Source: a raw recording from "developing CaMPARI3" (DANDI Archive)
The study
CaMPARI is a fluorescent calcium sensor that violet light converts permanently from green to red while calcium is high. Its fluorescence also dims reversibly when it binds calcium, opposite in sign to GCaMP. To develop CaMPARI3, CaMPARI1 and candidate variants were expressed in mice with viral vectors and compared by two-photon imaging of visual cortex.

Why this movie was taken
It is one of many recordings for that comparison, not picked for what it shows, and may be uneventful. Mouse AAV CaMPARI 1 C5 (P60) expresses CaMPARI1 from a local AAV injection; primary visual cortex, 170 µm deep by the recording's name, 950 nm excitation. Whether stimuli were shown is not stored. Left: fluorescence (active neurons should darken). Right: same area, fall below each pixel's 85th percentile in this clip, in noise units, 1 (black) to 10 (white). The clip covers 0 to 29.8 s: 150 frames, each averaging 6 raw frames (30 Hz), about 0.2 s apart, smoothed in time and space. Central 320x492 px of the 512x512 field; scale not recorded. The excerpt was placed using the authors' traces to include their clearest local dip, so it is not random. Motion and bleaching are uncorrected; flickering mottle is noise, and movement, stray light or vessel shadows can show.

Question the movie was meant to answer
Does CaMPARI1 fluorescence show local changes over time that could report neuronal calcium, and if so where and when?

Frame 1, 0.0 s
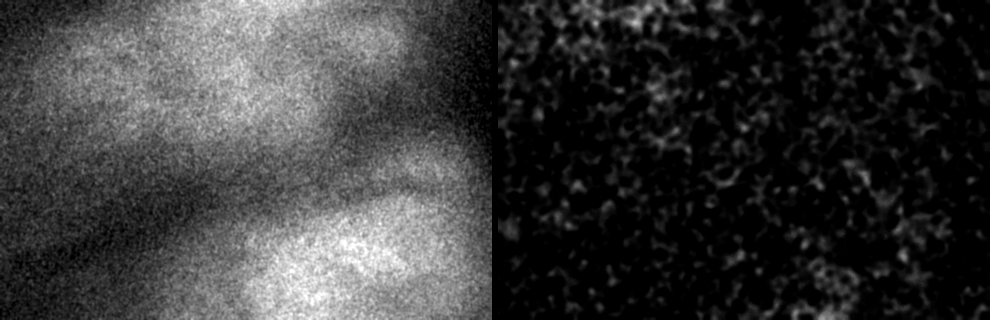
Layer 2/3 of mouse visual cortex, the likely depth at 170 µm, holds pyramidal cells, interneurons and a dense neuropil of dendrites and axons, fed by blood vessels from the surface. Neurons infected by the AAV make CaMPARI1. When a neuron fires, calcium enters through voltage-gated channels, binds the sensor's calmodulin, which then grips its M13 peptide, and the green chromophore dims. Pumps and exchangers then clear the calcium, but CaMPARI1 releases calcium slowly (PMC6202339), so fluorescence may recover later than calcium itself. Violet light would make the change permanent, but none is described here, so the recording probes only the reversible dimming: an active cell or patch of neuropil should darken briefly and stand out in the fall map.

At the start, the tissue expresses the sensor in broad, diffuse patches. A single frame is too noisy to outline cell bodies, so their absence here is no evidence that somata are missing from the plane. A dark oblique band between the patches is probably the shadow of an overlying vessel, though weak expression could contribute. The fall map holds fine, scattered mottle, denser along the upper cut edge, and nothing shaped like a soma. No neuron can be called active yet, and one frame cannot show whether this is a resting level.

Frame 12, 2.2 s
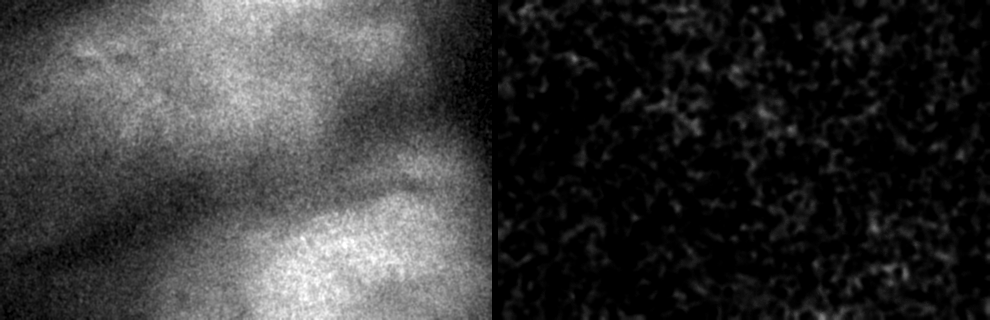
The neurons and neuropil show no clear local calcium event in these 2.2 s, but the tissue along the upper edge is brightening. It starts dim and gains about 3.5% between 0.8 and 1.8 s, a gradual change shared over a wide strip and too steady to be noise. Recovery of dimmed neuropil, as calcium leaves the sensor, could do this. So could less blood in a vessel at or above that edge, which would let more light through, or a small change in depth. Sideways drift is a poor explanation, since the tissue moves by less than a tenth of a cell-body width.

The dark gaps in the upper expressing patch look crisper after about 1.2 s mainly because the first frames are noisier, so this does not report refocusing. They are probably small vessels or unlabelled cells, and they keep their place, as does the oblique dark band. A faint streak in the fall map near the outer part of the upper area lasts to 2.2 s, too weak to call an active process.

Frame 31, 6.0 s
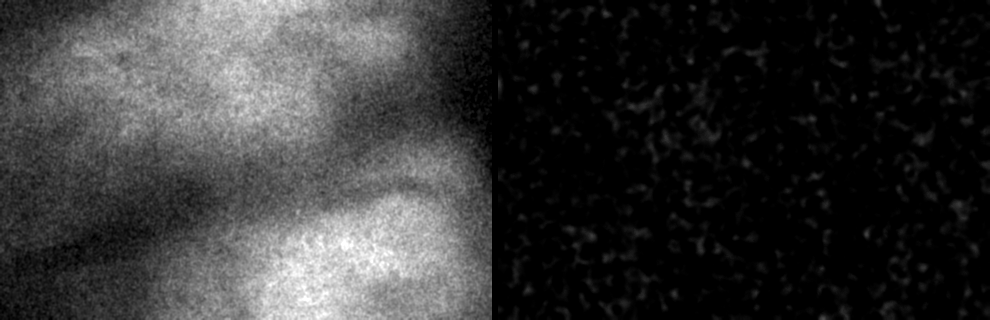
One small patch of tissue in the lower expressing area is the first candidate for a local calcium rise. At the cut edge of the field, a compact deficit is faint at 2.2 s, strongest around 3.4 to 4.0 s at about 5% below its surroundings, and absent by 6.0 s. It outlasts most mottle and stays in place, as expected if calcium-bound CaMPARI1 dimmed in one cell or a cluster of processes and then recovered. A second small patch, near the inner margin of the upper expressing area, dips by a similar amount from about 3.6 to 4.6 s. Both are only as deep as noise reaches in comparable patches, so neither is secure.

A shared change comes first. The whole field loses a little over 1% by 2.6 s, the lower area about 2%, and regains it by about 4.2 s. Neurons in both areas could share activity, but a change so widespread, extending into weakly expressing tissue, suits blood volume or light at least as well. The cleft in the lower tissue, perhaps a small vessel, keeps its shape within noise, so there is no sign that a focus shift made the candidate.

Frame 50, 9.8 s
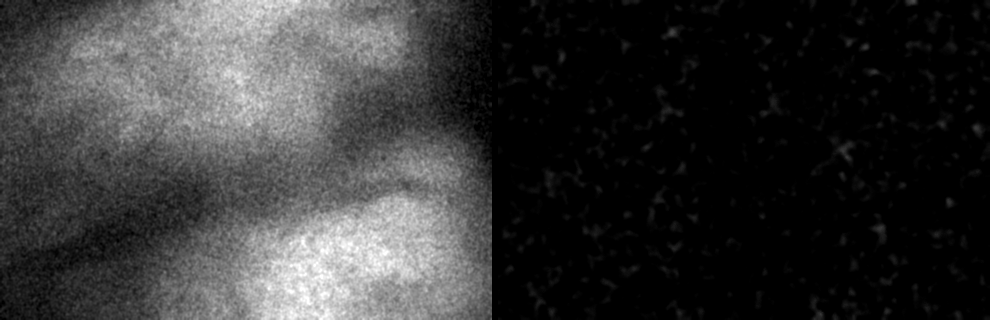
The neurons show no convincing calcium event here, and the tissue brightens slowly, by about 1% from 6.0 to 9.8 s. In the fall map, mottle thickens slightly around 8 s and then thins to its sparsest by 9.8 s. A change shared this widely suggests blood volume, light or common low-level activity, not calcium entering one cell. A branching, process-like line in the upper tissue at 8.6 s breaks up by 9.2 s, so it cannot be called an active dendrite.

The upper corner's weak deficit also returns at 6.6 to 7.2 s and clears, showing that this edge fluctuates more than the rest. Small flecks recur at the lower cut edge from 6.6 s, where the first candidate lay, but are too weak to separate calcium-bound sensor from noise. The cleft and the small dark gaps keep their shape within noise, so the brain is fairly still and a shift in focus is not needed to explain these faint changes. The earlier candidate remains unconfirmed.

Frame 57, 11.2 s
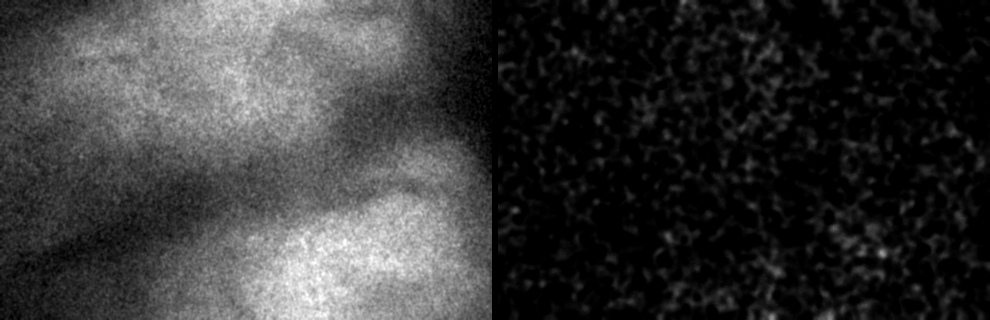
A patch of neuropil or unresolved cells in the lower expressing area begins to dim slightly before the rest of the tissue, making it a second candidate for a local calcium rise. A loose cluster of deficits gathers there by 10.2 s, inside the bright tissue just below the cleft and away from the earlier candidate at the cut edge. By 11.2 s it has a compact core about the size of a cell body, some 4% dimmer than its surroundings. This persistence in one place is what calcium-bound CaMPARI1 should produce, and recovery has not begun.

From about 10.6 s the upper expressing area dims too, and by 11.2 s the whole field has lost about 3%, including weakly expressing tissue. Shared neuropil activity could do this, but so could more blood absorbing light above the plane. The lower area leads the upper by only 0.2 to 0.4 s, which is weak evidence for a separate local origin. The compact core, which dims beyond its own neighbourhood, is the better sign of something local.

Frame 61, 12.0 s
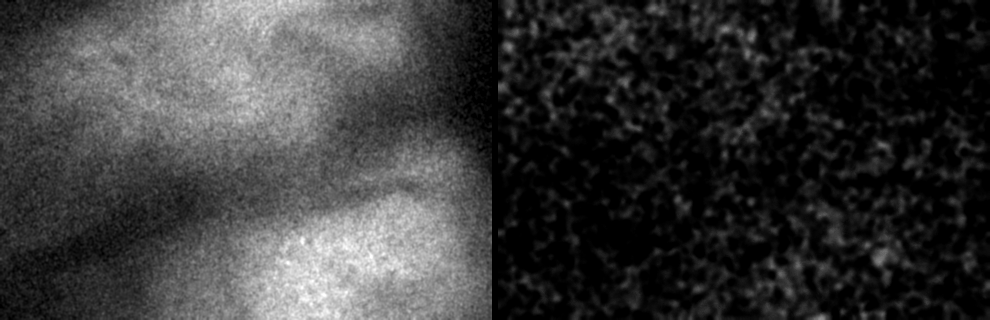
The second candidate, in the lower expressing area, deepens and holds without recovering, while the rest of the field keeps darkening. Below the cleft, one compact, cell-sized spot keeps its place and is about 7% dimmer than its surroundings from 11.6 to 12.0 s. It lies on a bright, cell-like structure that single frames are too noisy to outline. A cell, or a small group of processes, loaded with calcium would do this, and CaMPARI1's slow release of calcium could prolong the dimming after firing. The dip stays when the small sideways motion of the tissue is corrected, so lateral drift does not make it.

Around it the whole field is now nearly 5% below its level at 9.8 s, and deficits thicken most toward the upper edge and outer corner, where weaker ones came and went earlier. Shared neuropil activity remains possible, but blood-related light loss is a strong alternative: in mouse visual cortex even calcium-insensitive GFP dims as vessels dilate (PMC12119086). Depth movement cannot be excluded, though the cleft and dark gaps keep their form.

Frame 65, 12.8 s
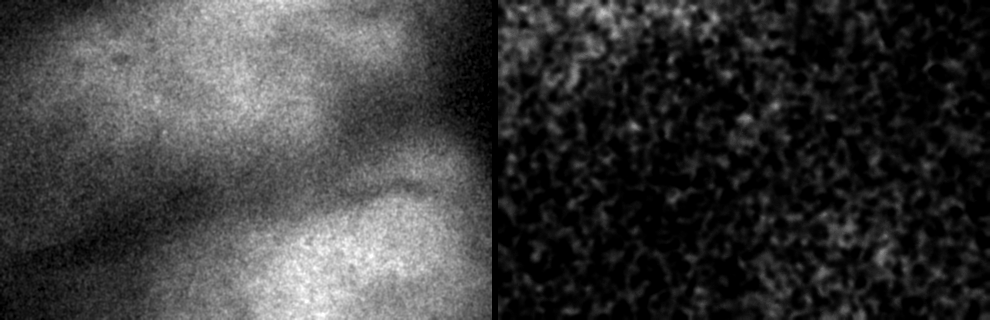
Tissue along the upper edge and outer corner of the upper expressing area dims further, while the compact spot in the lower area stays dim. The edge deficit thickens from 12.4 s and reaches about 10% by 12.8 s, against 5 to 6% for the rest of the field. A uniform brightness loss or bleaching explains such a gradient poorly. Sideways displacement does too, because the small motion measured would alter this edge by less than 0.5%. Dilation of a vessel at or above the edge, a depth change or strong local neuropil activity remain possible.

Within the upper deficit, a short curved streak appears by 12.4 s and holds its place. Calcium-bound CaMPARI1 in a dendrite could do this, yet it is no stronger than nearby mottle. In the lower area, the spot looks less distinct in the fall map because the tissue around it is dimming as well. Against its surroundings it remains about 6.5 to 7% down through 12.8 s, so calcium clearance has not started there and the candidate remains unconfirmed.

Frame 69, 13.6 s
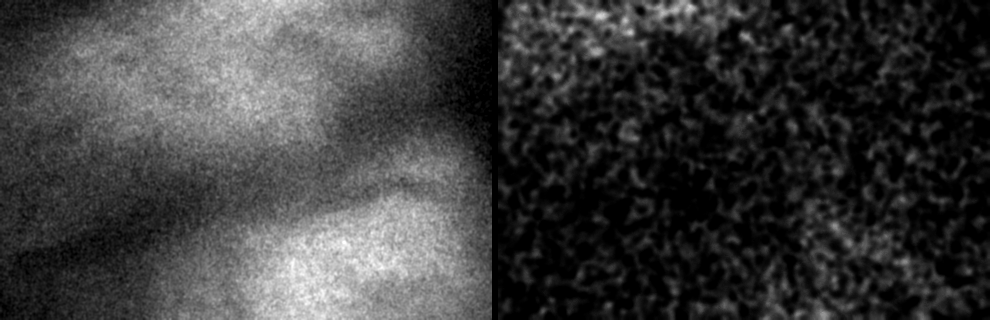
The lower area's compact spot begins to recover against its surroundings while a wider part of that area dims. Its local deficit shrinks from about 6.5% at 12.8 s to 3% by 13.6 s, as the broader cluster reaches toward the cleft. Calcium leaving the sensor in one cell, while neighbouring neuropil becomes active, would look like this. A blood-related dimming spreading across the field, now 6% down, could supply the broader part, but would not by itself let one spot recover. The upper edge stays dim, and the curved streak there breaks up by 13.6 s, weakening the idea of an active dendrite.

More local is a third candidate, near the inner margin of the upper expressing area. A point-like deficit becomes a compact, rounded patch by 13.2 s, almost 6% below its surroundings, and halves by 13.6 s. It lies on a bright, cell-like crescent and in the same place as a weaker dip near 4 s, so one cell could be involved. Its depth is still within what noise can reach, and a similar spot nearby fades by 13.6 s.

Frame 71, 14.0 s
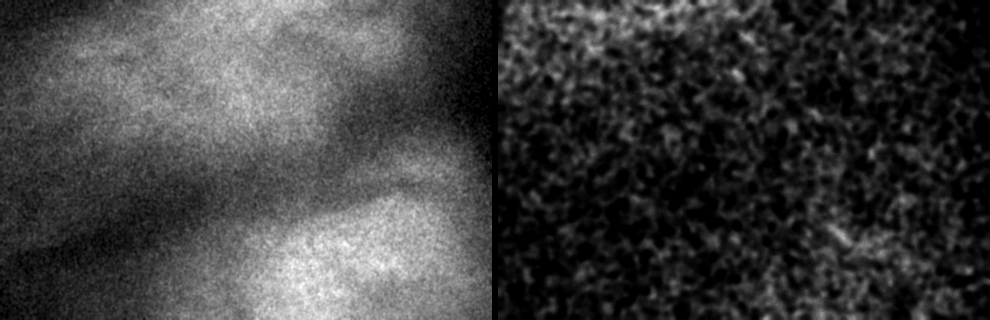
The whole field keeps dimming, reaching about 7% below its level at 9.8 s, and a thin, straight element in the lower expressing area, possibly a length of dendrite, dims beyond that. Two separate deficits at 13.6 s join into a short streak by 13.8 s. The streak stays in place and reaches about 7.5% below its immediate surroundings at 14.0 s. Calcium-bound CaMPARI1 along one neurite would dim a line like this. It lies nearer the cleft than the compact spot, so it is a separate place. However, the temporal smoothing makes neighbouring frames alike, and no matching process is visible in the fluorescence, so chance alignment of noise is possible.

The surrounding tissue dims too: deficits thicken across much of both areas and the upper edge has lost about 13%. That spread suggests shared neuropil activity or more blood absorbing light, with a depth change not excluded. The third candidate fades into this mottle after about 1 s, too weak and short to separate a cell's calcium from noise.

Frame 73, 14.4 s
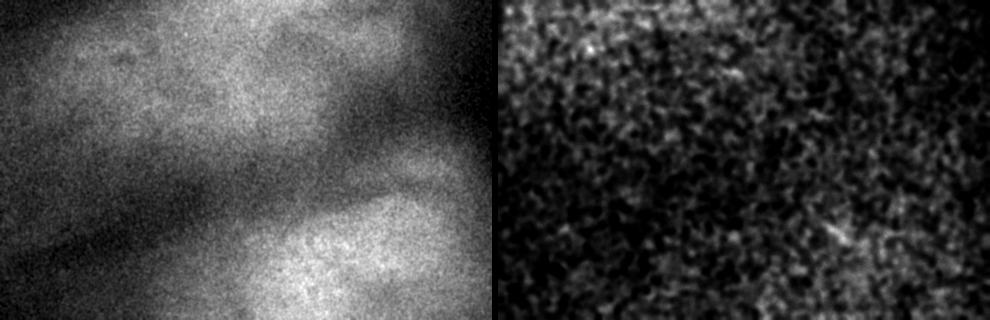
The cortical tissue reaches its deepest dimming so far, about 8% below its level at 9.8 s across both expressing areas and about 6% in weakly expressing tissue. The two expressing areas bottom out together at 14.4 s, the upper edge with them at about 13%. Such a synchronous low could reflect widespread neuropil activity, but its reach into weakly expressing tissue suits more blood above the plane, or another shared loss of light, better than calcium in particular neurons.

The possible neurite in the lower area stays dim within this and no longer deepens: its streak is about 7% below its surroundings, much as at 14.0 s. A thin process still holding calcium-bound CaMPARI1 would do this. By 14.4 s a hazy deficit lies beside it and the patch below is more diffuse, so nearby neuropil may share the dimming. In the upper area, a point-like deficit strengthens near the outer corner from 14.2 s, but within the strongest part of the shared dimming it cannot be assigned to one cell.

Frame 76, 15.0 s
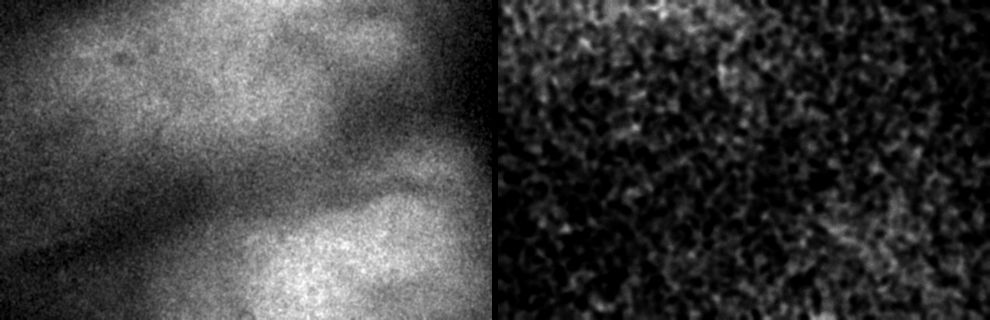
The tissue begins to recover from its deepest dimming, rising about 1% by 15.0 s, and the possible neurite in the lower area starts to lighten with it. The streak loses its sharp outline in the fall map between 14.6 and 15.0 s, but it is still about 5% below its immediate surroundings, roughly two thirds of its peak. Calcium clearance from one thin process, reported by a sensor that releases calcium slowly, would suit this partial recovery. The haze around it also remains.

The upper area recovers mainly in its outer corner and interior, leaving the deficit concentrated along the upper edge. The point-like spot near that corner stretches and weakens, while a short upright element deeper in this area strengthens from 14.8 s. Near the inner margin, the patch that was the third candidate dims again, to about 4 to 5% below its surroundings by 15.0 s. Repeated dips on the same cell-like structure are what a cell firing more than once could give, though each is shallow enough to be noise.

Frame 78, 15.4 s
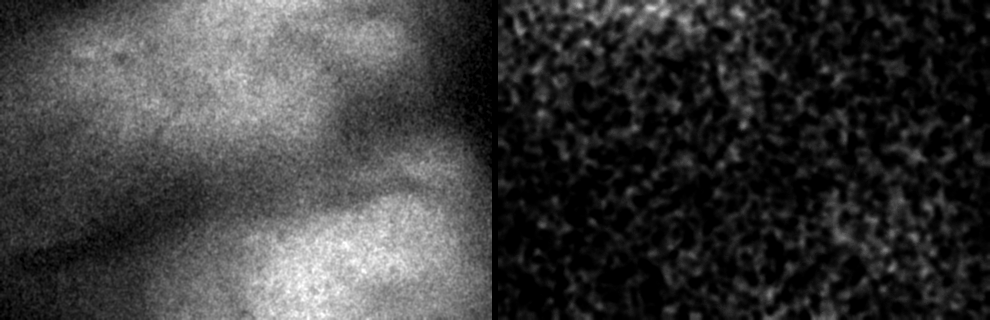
Most of the tissue brightens back, and the lower neuropil recovers as part of this shared rise. The haze there thins through 15.2 s, and by 15.4 s the streak has broken up in the fall map, though the tissue along it is still about 4.5% below its surroundings. Falling calcium would release the sensor and restore fluorescence like this, roughly 5 s after the area began to dim. A course of that length suits repeated or pooled activity, or slow release by the sensor, better than one brief burst.

However, mottle also thins in the weakly expressing tissue, and the upper area's upright element fades over the same frames, so much of the recovery is common to the field. More light reaching the plane as blood volume falls would do the same. The upper edge stays dim while the rest recovers, still about 11% down. Motion sideways is too small to account for that, so a vessel near the edge, a depth change or lasting local activity are better explanations. The third candidate's patch also stays dim, at about 5%.

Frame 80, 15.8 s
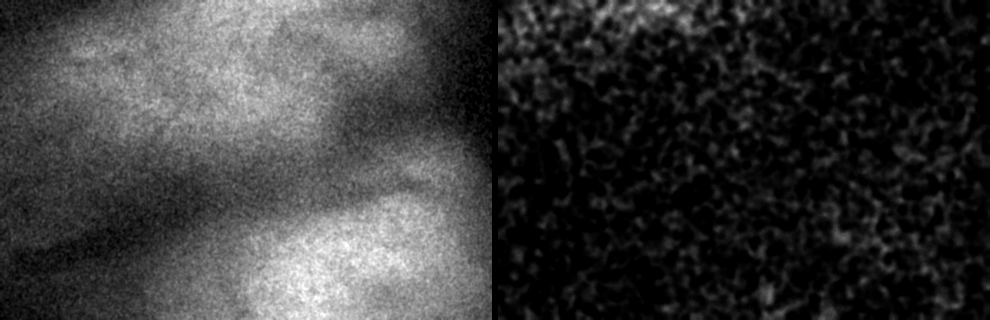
The lower neuropil keeps recovering along with the rest of the field, which is now about 5% below its level at 9.8 s. Falling calcium releasing CaMPARI1 is consistent with this, but so is a common gain of light. The compact spot of the second candidate matches its surroundings again, so whatever dimmed it locally is over. The loose cluster thins evenly from 15.4 to 15.8 s, leaving small flecks. One upright fleck near the lower cut edge persists, and could be a process clearing calcium slowly or noise made steadier by the smoothing.

The patch near the inner margin of the upper area also begins to recover, after about 1 s of dimming. The upper edge remains about 10% down as the interior beneath it clears. This confinement argues against uniform bleaching. The cleft and the small dark gaps keep their form within noise, so no focus shift is evident; a slow vessel-related light change at that edge, or sustained local activity, fits better.

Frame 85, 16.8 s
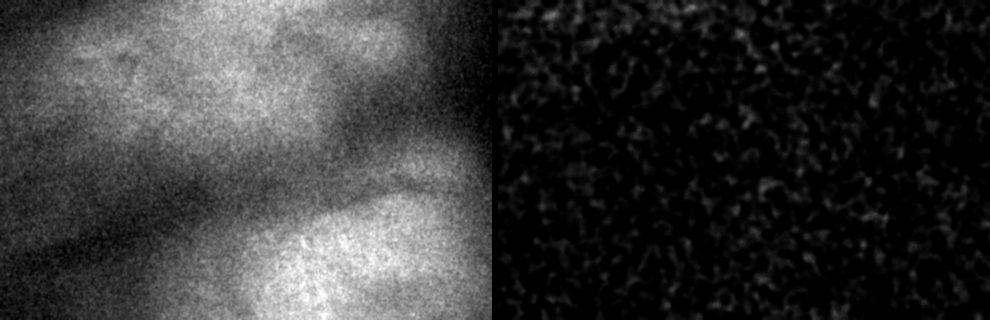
The tissue along the upper edge, the part still most dim, now recovers, though neither it nor the field is fully back. The edge rises from about 10% to 6% below its level at 9.8 s by 16.8 s, and the field as a whole from 5% to 3%. The fall map shows only a faint trace because such small deficits hardly exceed the noise. Reversible recovery argues further against bleaching. Calcium clearing after prolonged neuropil activity could do this, and so could a vessel narrowing again and letting more light through. Sideways tissue motion is far too small to restore this much brightness.

In the lower area, the last small spot and the fleck near the cut edge both fade within about 0.4 s, so neither marks a cell holding calcium for long. A compact spot in the upper area forms around 16.0 s and dissolves by 16.8 s, probably noise. No new candidate emerges.

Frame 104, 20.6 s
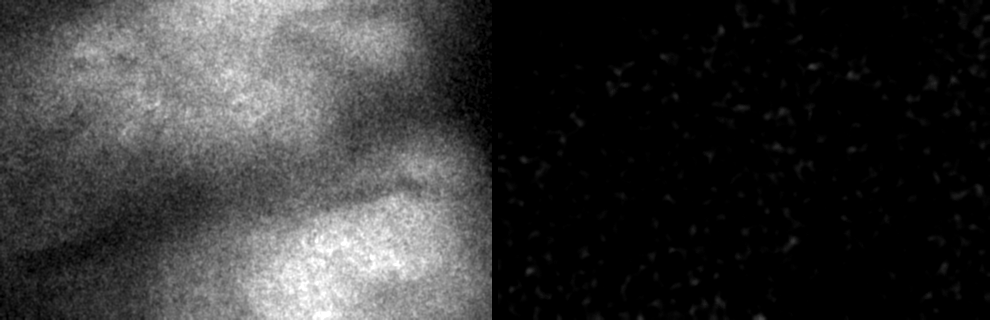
The cortical tissue brightens as a whole, and no local calcium event is visible. Residual deficits thin from 17.4 s, linger longest toward the weakly expressing side at 18.0 to 18.8 s, and are almost absent at 19.4 to 20.0 s. Brightness peaks at 19.6 to 19.8 s, about 2.6% above the level at 9.8 s, so the earlier level was not a fixed resting baseline. The upper edge, which had dimmed most, now overshoots most, by almost 7%.

Less tonic activity could do this, because lower resting calcium leaves more CaMPARI1 unbound and bright. Yet weakly expressing tissue and the dark band brighten too. The same edge swings furthest in both directions, as expected near a vessel that narrows and dilates, so a shared change in blood volume or light is likelier; bleaching alone would go the other way. The tissue also shifts very slightly opposite to its position during the dimming, by under a tenth of a cell-body width, so the same physiological event may move and shade it.

Sparse mottle returns by 20.6 s without a soma or process, and the small fleck in the lower area is too brief to count as a candidate.

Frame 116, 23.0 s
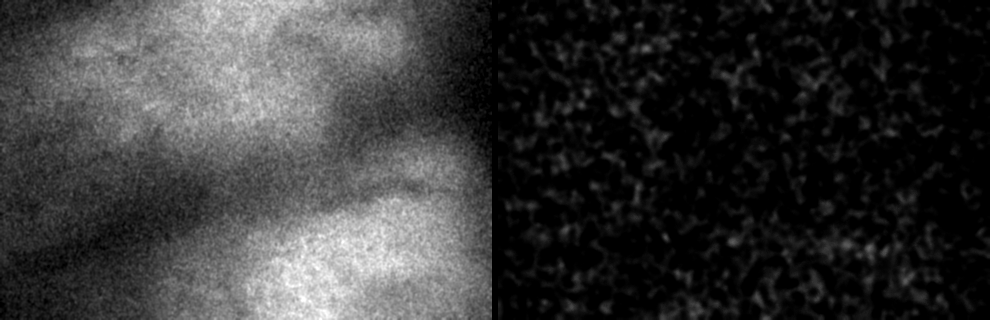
The cortical tissue dims again as a whole, reversing the brightening that peaked near 19.8 s. Weak deficits thicken from 21.0 s and by 23.0 s cover both expressing areas, the dark band and much of the weakly expressing tissue, with the field about 3% below its level at 9.8 s. Such a shared fall suits a change in blood volume or light better than calcium entering particular neurons. Widespread neuropil activity that also dilates vessels could produce both.

Within it, the lower neuropil shows two weak local gatherings. A loose cluster appears by 21.4 s and scatters by 22.2 s, too briefly to count. From 22.6 s, spots line up in a flat band below the cleft, still there at 23.0 s. Calcium-bound CaMPARI1 in nearby processes could do this, but no soma or neurite is outlined and noise grains could align by chance. The places of the earlier second and third candidates are not dim against their surroundings. No recovery has begun.

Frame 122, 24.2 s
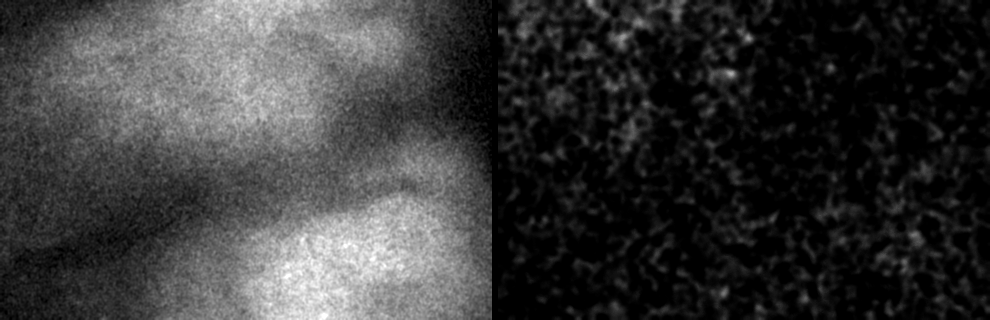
Dimming now concentrates in the upper expressing area, where a rounded patch of tissue becomes a fourth candidate for a local calcium rise. Toward the outer corner, a haze at 23.6 s gathers into a compact, roughly round deficit by 24.2 s, about 5% below its surroundings. One cell body or a knot of processes loading calcium could do this, but noise reaches the same depth elsewhere. An upright, process-like streak is clearest at 23.8 to 24.0 s and already diffuse by 24.2 s. It lies at the inner margin, on the patch that was the third candidate, which has begun to dim again. A small spot deeper in this area strengthens from 23.6 s.

In the lower neuropil, the flat band briefly condenses into one spot at 23.2 to 23.6 s, then disperses by 24.0 s. The cell-like structure of the second candidate also turns dim again, some 4% below its surroundings by 24.0 s.

These small dips return as the whole field darkens, as near 12 s. That timing fits neurons and vessels acting together, but it also fits a shared light or depth change acting on bright structures.

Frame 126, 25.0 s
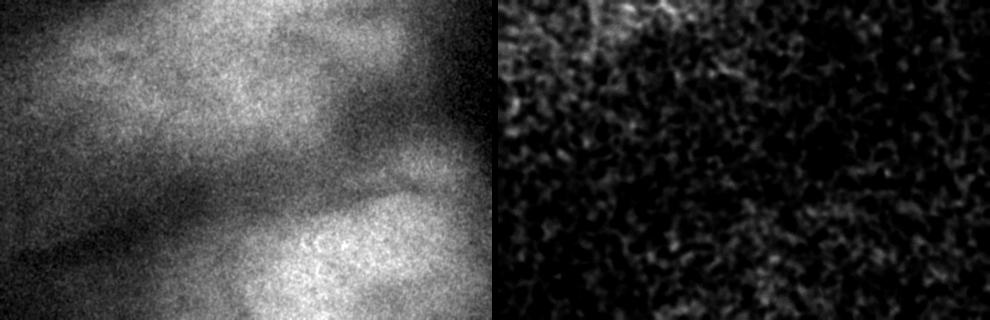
The tissue along the upper edge and outer corner dims again, repeating the episode near 12 to 13 s, while the fourth candidate dissolves. Its rounded deficit loosens by 24.4 s and has broken into mottle by 24.6 s, so noise is likelier than a cell body holding calcium. The edge deficit strengthens from 24.6 s and is broad and continuous by 25.0 s, about 10% down, twice the loss of the whole field. Shared neuropil activity could bind calcium to CaMPARI1 there, but the return to the same edge, ahead of no particular cell, suits a vessel shading it again. Sideways motion remains too small to do this.

A short element near the outer margin of the upper area appears by 24.6 s and holds its place, but is too small to call a neurite. At the inner margin, the upright streak loses its shape by 24.8 s, although the patch beneath it stays about 3 to 4% dimmer than its surroundings. In the lower neuropil, weak deficits gather loosely, and the second candidate's spot remains about 4% down and is deepening by 25.0 s.

